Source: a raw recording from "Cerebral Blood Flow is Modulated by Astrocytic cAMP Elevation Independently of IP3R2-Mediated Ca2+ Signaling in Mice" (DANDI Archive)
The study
The authors ask whether a rise in astrocyte cAMP changes blood vessel diameter in mouse cortex, and whether this needs calcium release through IP3R2. They image astrocyte cAMP, astrocyte calcium or labelled plasma, with light-driven cAMP production, startle or whisker stimulation, and control and knockout mice.

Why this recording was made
It is one of several startle sessions in awake mice, a comparison without the light-driven enzyme mentioned. Male, about 17 weeks, Mlc1-PinkFlamindo: the astrocyte sensor brightens as cAMP rises. One-photon macroscope, cortex from above, both hemispheres; vessels are dark, single cells unresolved. Left: fluorescence. Right: smoothed change from the first 16 s (mid-grey none, white brighter, black dimmer; ±12.5%). Clip 0-119.2 s, 150 frames, 0.8 s apart, each averaging 4 raw frames; raw frames 601-1200 of 7440. Startle times are not stored; one probably falls near 24 s, inferred from other recordings. Small sideways shifts were corrected, bleaching was not. Blood volume, movement and bleaching also alter brightness. Scale not recorded; view may be rotated or mirrored. Not chosen for its content, so may be uneventful.

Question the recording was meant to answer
Does sensor brightness over the cortex change around a startle and, if so, when, where and in which direction, and could blood volume or movement explain it?

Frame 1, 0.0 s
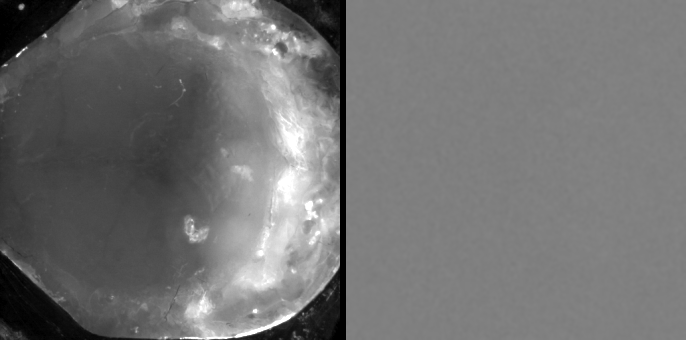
The cortical astrocytes of this awake mouse appear to be near their resting cAMP level, with no region departing from baseline: the change map is almost uniformly neutral across both hemispheres. That map is referenced to the first 16 s, which include this frame, so it shows steadiness, not the absolute cAMP concentration.

Astrocytes tile the cortex and wrap its vessels with endfeet. In other work, startle makes locus coeruleus neurons release noradrenaline widely. Astrocytic β-adrenergic receptors can then drive adenylyl cyclase through Gs to make cAMP, while α1 receptors release calcium through IP3R2. Pink Flamindo, expressed from the Mlc1 promoter, brightens when it binds cAMP, so each point here pools many astrocytes and their processes. The experiment asks whether arousal alone, with no light-driven cyclase mentioned, shifts that pool.

The fairly even, dim cortex carries a faint dark line that is probably the midline with its venous sinus, where blood absorbs light. The much brighter margin and patches are probably bone, meninges or window material, and weak evidence about astrocytes. Haemoglobin matters because a startle also changes blood volume: dilation could dim the sensor, and constriction could brighten it, without any change in cAMP.

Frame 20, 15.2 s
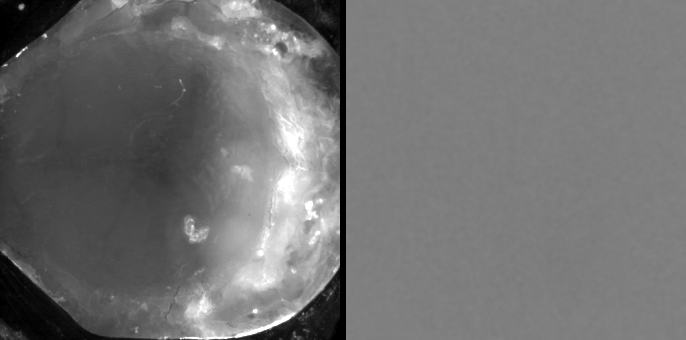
The astrocytes hold their pooled cAMP signal steady through these 15 s: the change map stays neutral over both hemispheres, with only faint flicker and no lasting brightening or dimming along the midline, around vessels or in any cortical region. Cyclase production and phosphodiesterase breakdown are therefore probably near balance, although small or opposing changes in single cells would be averaged away at this resolution.

The blood-volume signal is quiet too, since no vessel-shaped or cortex-wide dimming appears, and bleaching has not produced a visible decline over this stretch. Because all these frames belong to the reference period, a slow trend would be partly centred out, but a sharp rise within it would still show. This gives a usable baseline: a later change well above this flicker would need a new cause, whether cAMP, blood volume or movement.

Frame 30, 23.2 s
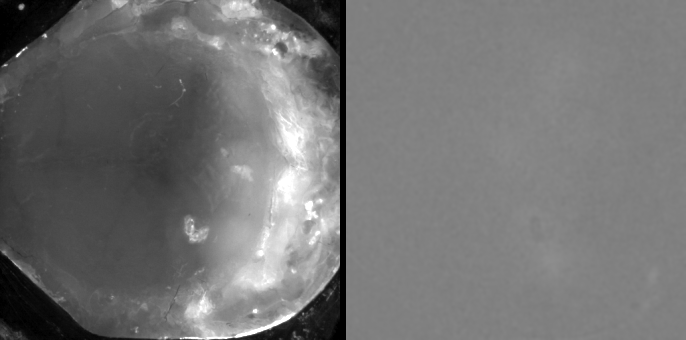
The cortex leaves its steady state at the very end of this interval. The pooled astrocyte signal stays at baseline through 22.4 s, then by 23.2 s faint, diffuse brightening appears within one 0.8 s step. It is clearest, near 1%, in a patch beside the bright surface material on one side of the midline and in another close to the midline; a weaker one, about 0.5%, lies farther out on the opposite side. The change is small, but smoother and more spatially organised than the earlier flicker.

The paired pattern fits a brain-wide arousal input arriving near the presumed startle, but the cause is open. Receptor-driven cAMP synthesis could be starting, though this would be far too early for its bulk: in other work, cortical astrocyte cAMP took 30-40 s to peak when noradrenaline fibres were driven continuously (PMC6981284). Brief constriction, with less haemoglobin absorbing light, would also brighten the tissue. Movement is a serious rival: small dark and light marks appear at the same moment around the bright surface patch and at the non-cortical margin, as a flinch or focus shift would produce. A slow, lasting growth would favour cAMP; a quick return would favour movement or blood.

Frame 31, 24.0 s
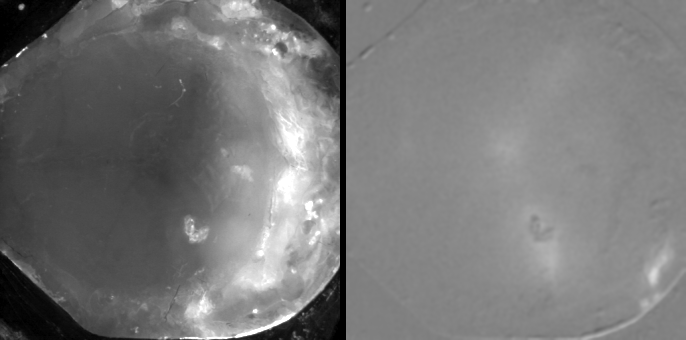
The astrocyte layer brightens across both hemispheres within this 0.8 s step. The middle of the cortex rises by about 1%, from under 0.5% in the most anterior tissue to about 2% posteriorly. The patch beside the surface material reaches roughly 4% and the one close to the midline roughly 3%; the outer one, on the opposite side, reaches only about 1.5%. The growth of those same patches makes flicker an unlikely explanation, and the timing fits the presumed startle.

The animal or its brain almost certainly moved too. Fixed structures now show displacement marks: a bright rim and a dark rim on opposite edges of the window, and a dark outline at the bright surface patch, whose fine detail also blurs. The non-cortical margin brightens as strongly as any tissue, and astrocyte cAMP cannot readily explain that. A flinch or focus shift could therefore supply much of this fast rise. Noradrenaline-driven cAMP synthesis may be beginning underneath, but this would be quick for it. Reduced blood volume remains possible, although no clear vessel-shaped brightening supports it yet.

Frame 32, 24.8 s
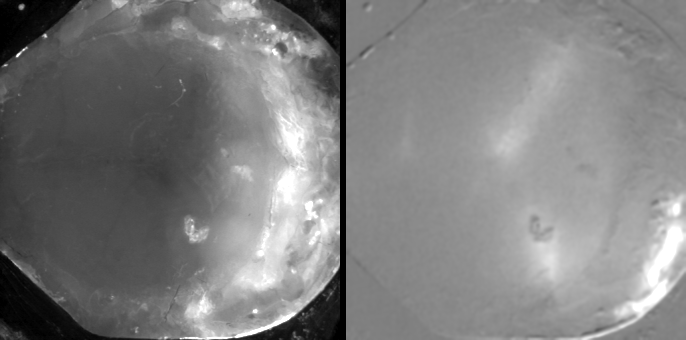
The cortex continues to brighten on both sides of the midline, but unevenly: the more anterior tissue only goes from about 0.7% to 1.3% above baseline, while the tissue behind reaches roughly 3-5%. In one hemisphere, the patch near the midline extends outward into an oblique band at about 4-6%; in the other, the existing patch strengthens to about 8% in a roughly mirrored position. The earlier "patches" now look like parts of a larger, paired structure, and a thin surface vessel over the anterior cortex also lights up faintly.

The band follows one of the darkest strips of tissue, possibly a large vein or sinus, or a boundary between brain regions. Less blood there would let more light escape, and with a vessel brightening too, I now take reduced blood volume more seriously than at 24.0 s. The brain moves as well: displacement marks persist, fine surface detail blurs as it would if focus changed, and the non-cortical margin jumps beyond the 12.5% limit. Sideways shift alone is tiny and could not make bands this strong, but a focus change might. Noradrenaline-driven astrocyte cAMP could underlie the broader rise, but these seconds cannot isolate it; what outlasts the movement will be more informative.

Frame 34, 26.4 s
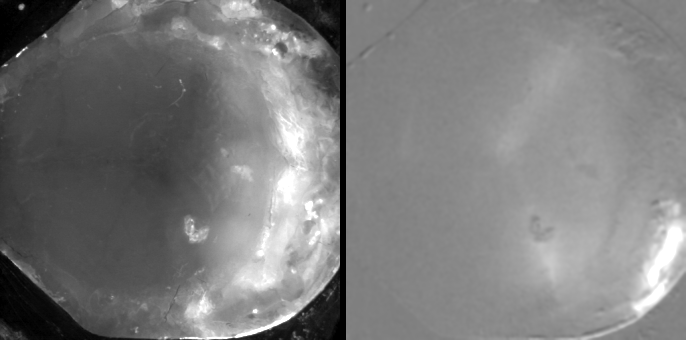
The cortex's fast brightening peaks and then begins to reverse. Both hemispheres hold or rise slightly to 25.6 s, when the patch opposite the oblique band reaches nearly 10%; by 26.4 s the anterior cortex falls back to about 0.7% above baseline and the tissue behind to about 3%. The oblique band, down to about 3%, and its counterpart, still near 6%, fade together but remain visible.

A fall this steep within 0.8 s is difficult to explain by astrocyte cAMP alone, since phosphodiesterase breakdown and sensor unbinding usually take longer. Returning blood volume fits better: a brief constriction would have brightened the tissue, and refilling or early dilation would now absorb more light. Such dimming could also hide a slower, noradrenaline-driven cAMP rise.

The non-cortical margin stays beyond the 12.5% limit while the cortex fades, so the two signals do not simply share one time course. Displacement marks soften around the surface patch and window edge but persist, and the surface detail starts to sharpen again, so partial recovery from movement remains a strong alternative.

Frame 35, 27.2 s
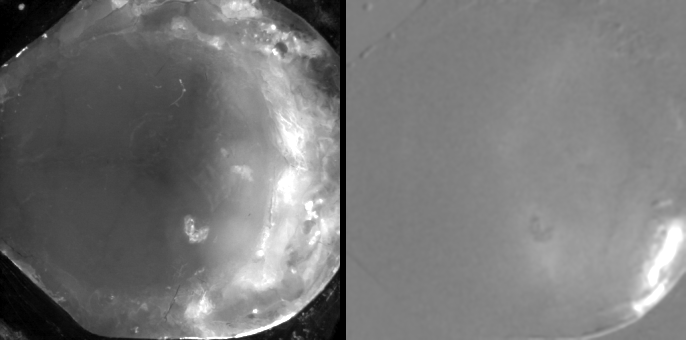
The cortex continues its rapid return toward baseline. Over this 0.8 s the anterior tissue of both hemispheres loses all of its brightening, and the oblique band falls to about 1%. The recovery is not complete everywhere: the band's counterpart beside the surface material keeps about 3.5%, and the tissue behind the cortex about 1.5%.

A rise and fall largely completed in about 4 s probably reflects mainly blood volume, movement or both, because astrocyte cAMP builds and clears far more slowly. In other work, the onset of locomotion quickly lowers haemoglobin in the large veins draining to the sagittal sinus and in meningeal veins, before haemoglobin rises in the cortical vessels (PMC11931294); refilling would restore absorption and dim the tissue as seen here. Near-baseline brightness does not rule out rising cAMP, which incoming blood could mask.

Displacement marks around the surface patch weaken in parallel, keeping movement recovery in play. The non-cortical margin nevertheless stays beyond the display limit, so it is a poor proxy for what drives the cortex. A fall below baseline would favour dilation.

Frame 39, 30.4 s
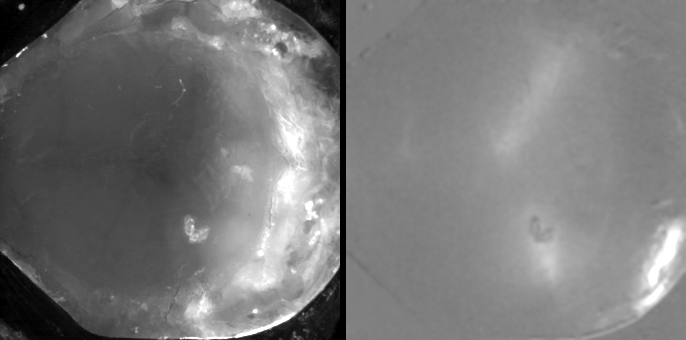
The cortex settles near baseline, then abruptly brightens again in the same paired structures. From 27.2 to 29.6 s the anterior cortex dips to about 0.3% below reference, only just outside its earlier flicker, so any dilation is small; the patch opposite the oblique band never fully clears, staying near 3%. By 30.4 s the oblique band is back at about 4% and its counterpart across the midline reaches about 6-7%, while most surrounding cortex rises by 1% or less.

A repeat within one 0.8 s step, along the same strips, argues against a slow build-up of astrocyte cAMP as its cause. If these strips are large veins or sinuses, they may be briefly losing blood, perhaps through a pressure change during a body movement. The displacement mark at the surface patch strengthens at the same moment and the fine surface detail blurs again, which supports movement, possibly a second flinch. The saturated non-cortical margin barely changes, so it may reflect a lasting shift left by the first event.

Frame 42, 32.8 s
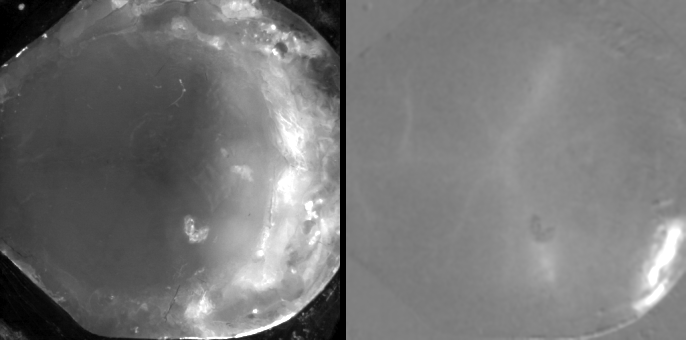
The cortex's second surge peaks at 31.2 s, when the oblique band reaches perhaps 5% and its counterpart about 8%, then fades within the next 1.6 s. As it fades, the bands join at the midline in a Y, with a faint stem along the midline and thin lines branching over the cortex. This layout probably marks the superior sagittal sinus, transverse sinuses and surface veins, which strengthens the venous reading of the bands.

Blood leaving those vessels briefly, through a pressure change or flinch, could explain the fast surge. The thin lines outlast its peak and sharpen at 32.8 s, so they may reflect something slower: narrower veins, or more oxygenated venous blood, which absorbs less red light. Neither requires astrocyte cAMP. The surface-patch mark also strengthens and then softens, so movement still contributes. Cortex between vessels is back near baseline, giving no clear sign of a sustained cAMP rise about 9 s after the presumed startle.

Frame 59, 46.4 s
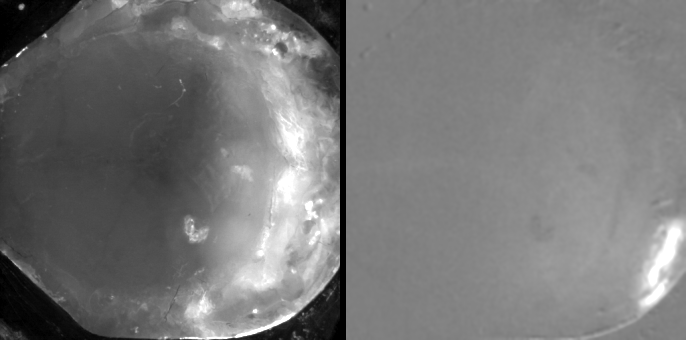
The large venous channels return gradually to their resting optical state. The Y of presumed sinuses holds nearly level, its arms about 2% above reference near the midline, until about 40 s, then fades; by 46.4 s the arms are below 1%, the surface veins are nearly gone and a faint midline trace remains, with about 2% left in the patch beside the surface material. My flinch-or-pressure account covers only the quick surge: this slow tail fits venous blood volume or oxygenation recovering after arousal better.

The cortex between vessels stays within about 0.3% of reference, so about 22 s after the presumed startle the astrocytes show no clear cortex-wide cAMP rise, although blood or bleaching could hide a small one.

Tissue beyond the Y's arms, probably midbrain or cerebellum, falls to about 0.4% at 36 s and then brightens smoothly from about 38 s to nearly 2% by 46.4 s. That pace would suit cAMP, but a slow fall in blood content would look the same. The saturated margin hardly changes meanwhile, so light scattered from it is a poor explanation, and the dark line there, seen also at 24.8 s, is probably surface material that does not brighten with the tissue around it.

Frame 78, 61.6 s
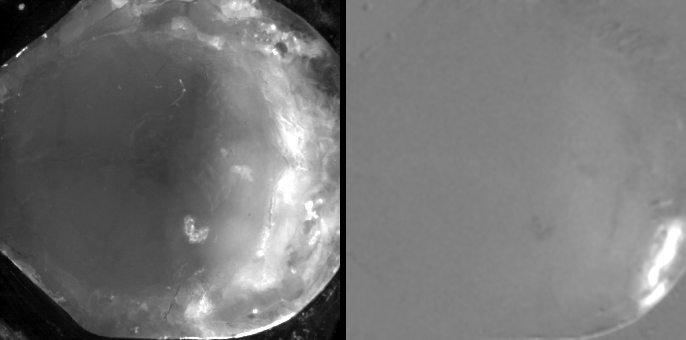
The cortex finishes its return to rest, while the tissue behind it, probably midbrain or cerebellum, stays slightly brighter. The faint midline trace is essentially gone by about 54 s, so the sagittal sinus is probably back near its resting blood content; the patch beside the surface material is the slowest to clear, halving from about 2.4% to 1.2%. The anterior cortex sinks by only 0.1-0.2%, to about baseline. Fading cAMP, returning blood volume or bleaching could each cause such a small drift, so nearly 38 s after the presumed startle there is still no clear sustained astrocyte cAMP rise in the cortex.

The posterior tissue reaches a broad maximum near 2% at about 54-55 s, then eases to about 1.6%. Bright surface material within it looks darker than its surroundings, so it has not risen with them, which argues against uniformly stronger illumination. The margin stays level while this tissue rises and eases, so scattered light from there is not the likely source. A slow rise lasting tens of seconds suits cAMP, which in other work peaked 30-40 s into sustained noradrenaline-fibre activity (PMC6981284), but blood volume or oxygenation could follow the same course.

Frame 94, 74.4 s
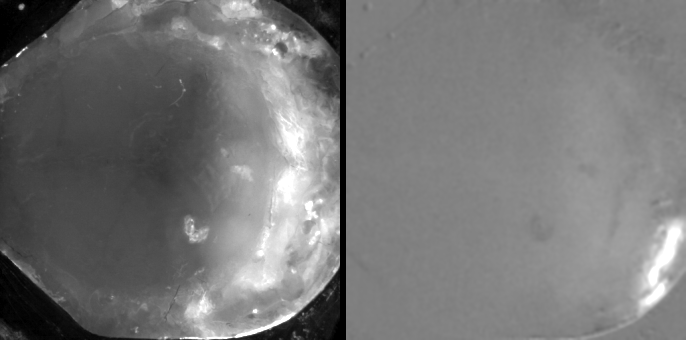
The cortex stays at rest: between 61.6 and 74.4 s both hemispheres hold within about 0.3% of reference away from the sinuses, and neither the Y of presumed sinuses nor the surface veins return. About 50 s after the presumed startle, the pooled astrocyte signal therefore shows no delayed cAMP rise in the cortex, and venous blood volume seems settled too. Small cAMP changes offset by bleaching would still be missed.

The tissue behind the cortex, probably midbrain or cerebellum, remains roughly 1.5-2% above reference. A plateau this long could reflect sustained cAMP or a lasting change in blood content, and brightness alone cannot separate them. The bright surface material near the cortical border stays within a few tenths of a percent of its own reference while the tissue around it is about 1.2% up, so its dark mark is contrast with brighter tissue rather than a loss of its own light. That places the change in the tissue and makes a general gain in illumination unlikely.

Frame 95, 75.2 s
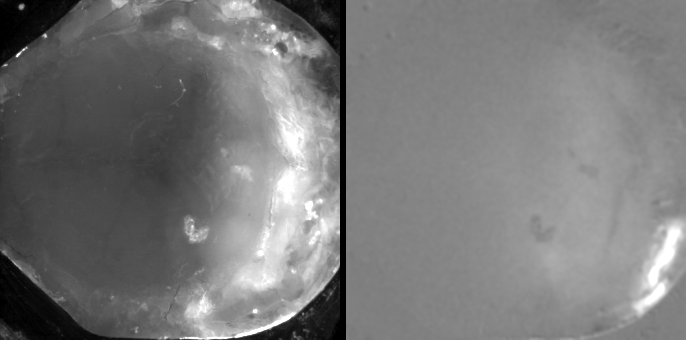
The resting period ends with a new fast event, centred on the posterior cortex and the tissue behind it. Within 0.8 s the posterior tissue rises from about 2% to 3% above reference, with a local patch at perhaps 3-4% beside the bright surface material and a weaker rise across the midline. The more anterior cortex changes much less.

This resembles the onset at 23.2-24.0 s, so the mouse may be having another arousal or flinch, though no stimulus time is recorded. Receptor-driven astrocyte cAMP would normally build over seconds, so this first step more probably reflects venous blood leaving or movement. The Y of presumed sinuses has not reappeared, which leaves the venous reading unproven here.

The bright surface material rises less than its surroundings, so its outline sharpens; added light or a focus shift could do this as well as a tissue signal. The saturated margin barely changes.

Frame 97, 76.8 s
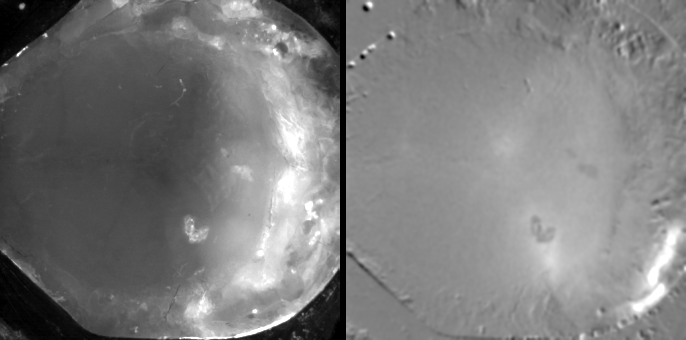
The cortex and the tissue behind it now go through a stronger fast event, which probably began after a brief pause. At 76.0 s the small rise eased slightly while the first faint displacement marks appeared at the window edge, so the 75.2 s step looks more like a weak precursor than the event's true start. By 76.8 s most of the cortex has risen to perhaps 1-2% above reference and the tissue behind it to about 4%. The patch beside the bright surface material reaches about 7%, and a patch near the midline about 5%.

Both patches lie near the presumed sinuses and resemble the onset at 24.0 s, so a second arousal or flinch is plausible. The mouse's head or brain almost certainly moved: specks and edges of the window, which contain no astrocytes, gain paired bright and dark rims, different parts of the field shift in different directions, and fine surface detail blurs. Movement, perhaps with venous blood leaving, explains a rise within 0.8 s better than receptor-driven astrocyte cAMP. Slower cAMP synthesis could follow, but only a rise that outlasts this movement would support it.

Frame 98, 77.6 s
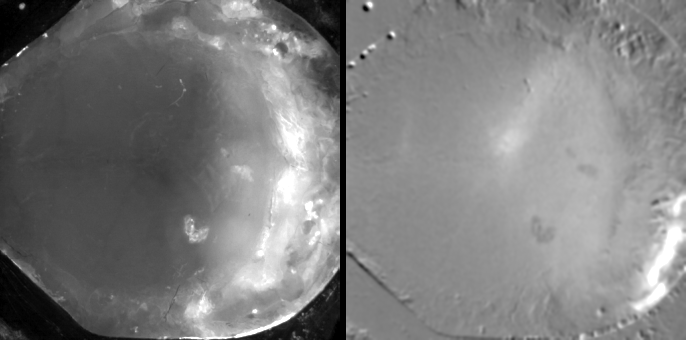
The two presumed transverse sinuses now change in opposite directions. Over this 0.8 s, the patch beside the bright surface material falls from about 7% to 3.5%, no brighter than its surroundings. Across the midline, the near-midline patch strengthens from about 5% to 7% and extends outward as the oblique band seen at 24.8 s.

Earlier surges lit both bands together, so their pairing is not fixed. A swap this fast is hard to explain by astrocyte cAMP, or by arousal acting equally on both hemispheres. Blood leaving one channel as the other refills would fit, perhaps because a twist or strain changes venous pressure. A tilt or focus shift could also do it.

The saturated margin widens and extends, so movement is probably continuing. Tissue behind the band is still brightening, to about 5%, while the anterior cortex stays within about 1-2%. The broad posterior rise could include cAMP, but only its persistence after the movement would support that.

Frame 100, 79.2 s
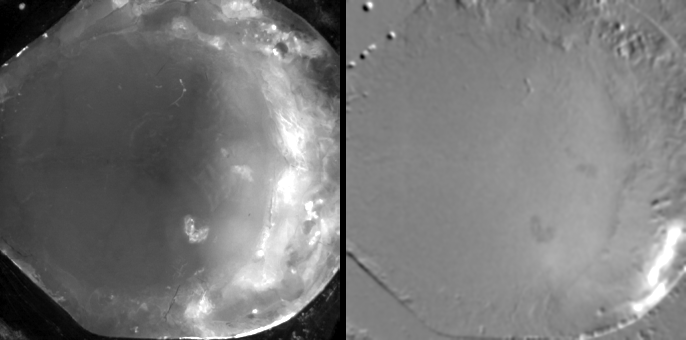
The presumed transverse sinus loses most of its brightening, and the cortex around it returns to rest. The oblique band fades from about 7% to 4-5% by 78.4 s and about 1.5% by 79.2 s, when it no longer stands out as a band and the anterior parts of both hemispheres are back within about 0.5% of reference.

The broad posterior rise, which I said could include cAMP if it persisted, drops from about 5% to 3%, slower than the band and still about 1% above its level before this event. A remainder only 1.6 s old is weak evidence for new astrocyte cAMP synthesis, and slower refilling could leave it too. Blood refilling the sinus would darken the band this quickly. The saturated margin also narrows over the same interval, so the head or brain settling after a movement explains the timing equally well. A small lateral posterior patch stays brightest, near that margin, where scattered light is possible.

The Y of sinuses and veins has not appeared, though after the first event it emerged only several seconds later. A slow cAMP rise could still follow or be masked by returning blood.

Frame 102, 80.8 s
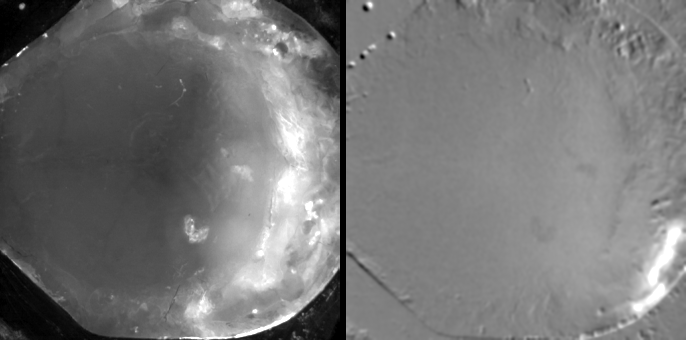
The last local remnant of the fast event clears, and the anterior cortex is back at rest. The small lateral posterior patch, near the presumed transverse sinus, loses about a third of its brightness by 80.0 s and blends into its surroundings, while the anterior parts of both hemispheres stay within about 0.6% of reference. The nearby saturated margin hardly changes meanwhile, so scattered light is now a weaker explanation for that patch. The final refilling of a venous channel, or tissue settling after movement, fits a loss within 0.8 s better than falling astrocyte cAMP.

The dark mark over the surface material also softens as the tissue around it dims, so the mark probably depended partly on that contrast. The posterior tissue pauses near 3% at 80.0 s, then falls to about 2.4%, still slightly above its level before this event and not yet settled. About 4 s after the event's peak began, neither a slower cAMP rise nor the Y of sinuses has emerged, though both could still be developing.

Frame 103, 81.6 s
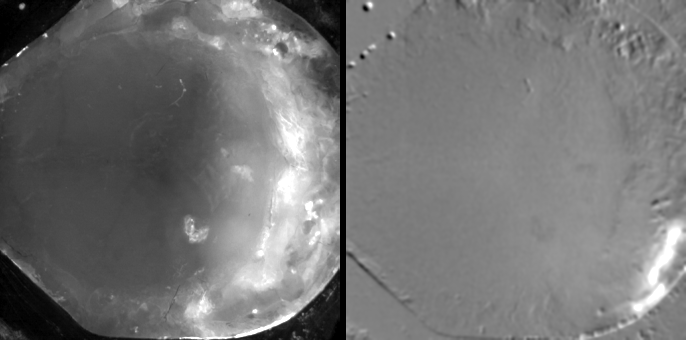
The cortex and the tissue behind it dim together, by about 0.2-0.4% anteriorly and 1% posteriorly over this 0.8 s. One hemisphere's anterior cortex is now about 0.4% below reference, and the posterior tissue near 1.4%, below its level before the second event. The posterior step is several times larger than any in the quiet baseline, so it is probably real, though small.

More blood entering the tissue after the fast event is a reasonable guess, since haemoglobin would absorb more light over a broad area; a similar, smaller dip followed the first event near 28 s. Falling astrocyte cAMP is less likely for so quick a step. The saturated margin and the displacement marks beside it hardly change, so new movement has little support, and bright material at the window edge does not dim with the tissue, which argues against a change in illumination.

Neither a delayed cAMP rise nor the Y of presumed sinuses has appeared about 5 s after the event began, though incoming blood could hide a small cAMP increase.

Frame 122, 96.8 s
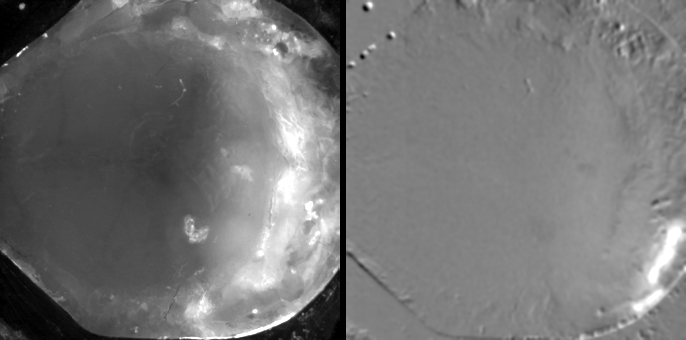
The venous system probably gives a delayed response to the second event, then recovers slowly. The dimming of 81.6 s first deepens slightly at 82.4 s, with one hemisphere's anterior cortex about 0.5% below reference, then reverses over the next 4 s, as a brief inflow of blood would. By 84.0 s a faint version of the presumed sinus Y and its branching veins appears, with the junction and a patch beside the surface material about 1.5-2.5% above reference and the midline stem nearer 0.5%. It persists at 86.4 s and fades over the next 10 s to a barely visible trace. This weaker repeat comes about 7 s after the fast peak, broadly as after the first event, while the margin and displacement marks hardly change. That favours a slow venous change, either less blood or more oxygenated blood, over new movement.

Cortex between the veins does no more than recover from its dip, to about reference, so it shows no clear astrocyte cAMP pulse, though haemoglobin or bleaching could hide a small one. Posterior tissue settles near 1.5%, slightly below its level before this event.

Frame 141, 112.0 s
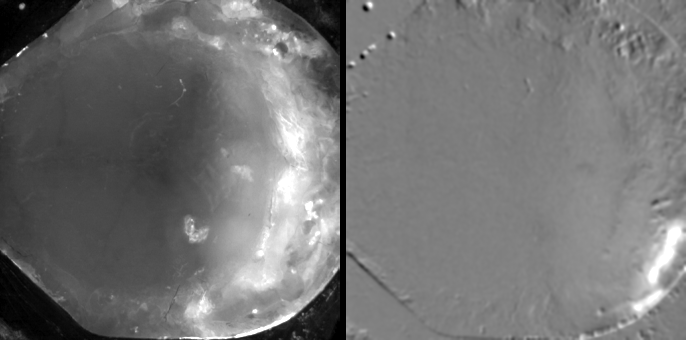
The cortex rests again after the second event. The last trace of the presumed sinus Y is no longer distinguishable, so venous blood content or oxygenation has probably settled. The anterior cortex drifts down by only about 0.1-0.2% over 15 s, ending just below reference, and the region of the sinuses by up to about 0.5%. Bleaching is the simplest guess for so slow a drift, though a small increase in blood or a slight fall in resting astrocyte cAMP would look the same.

About 35 s after the second event's fast peak, the astrocytes show no sustained cAMP rise in the cortex. With uncorrected bleaching pulling the signal down, an increase of a few tenths of a percent could still be hidden.

The posterior tissue, probably midbrain or cerebellum, begins to lose its extra brightness, from about 1.4% to 1% after about 105 s, while the neighbouring saturated margin and its marks stay as they were. A signal that decays beside unchanged marks is more likely slow blood or astrocyte physiology, or bleaching, than a lasting shift.

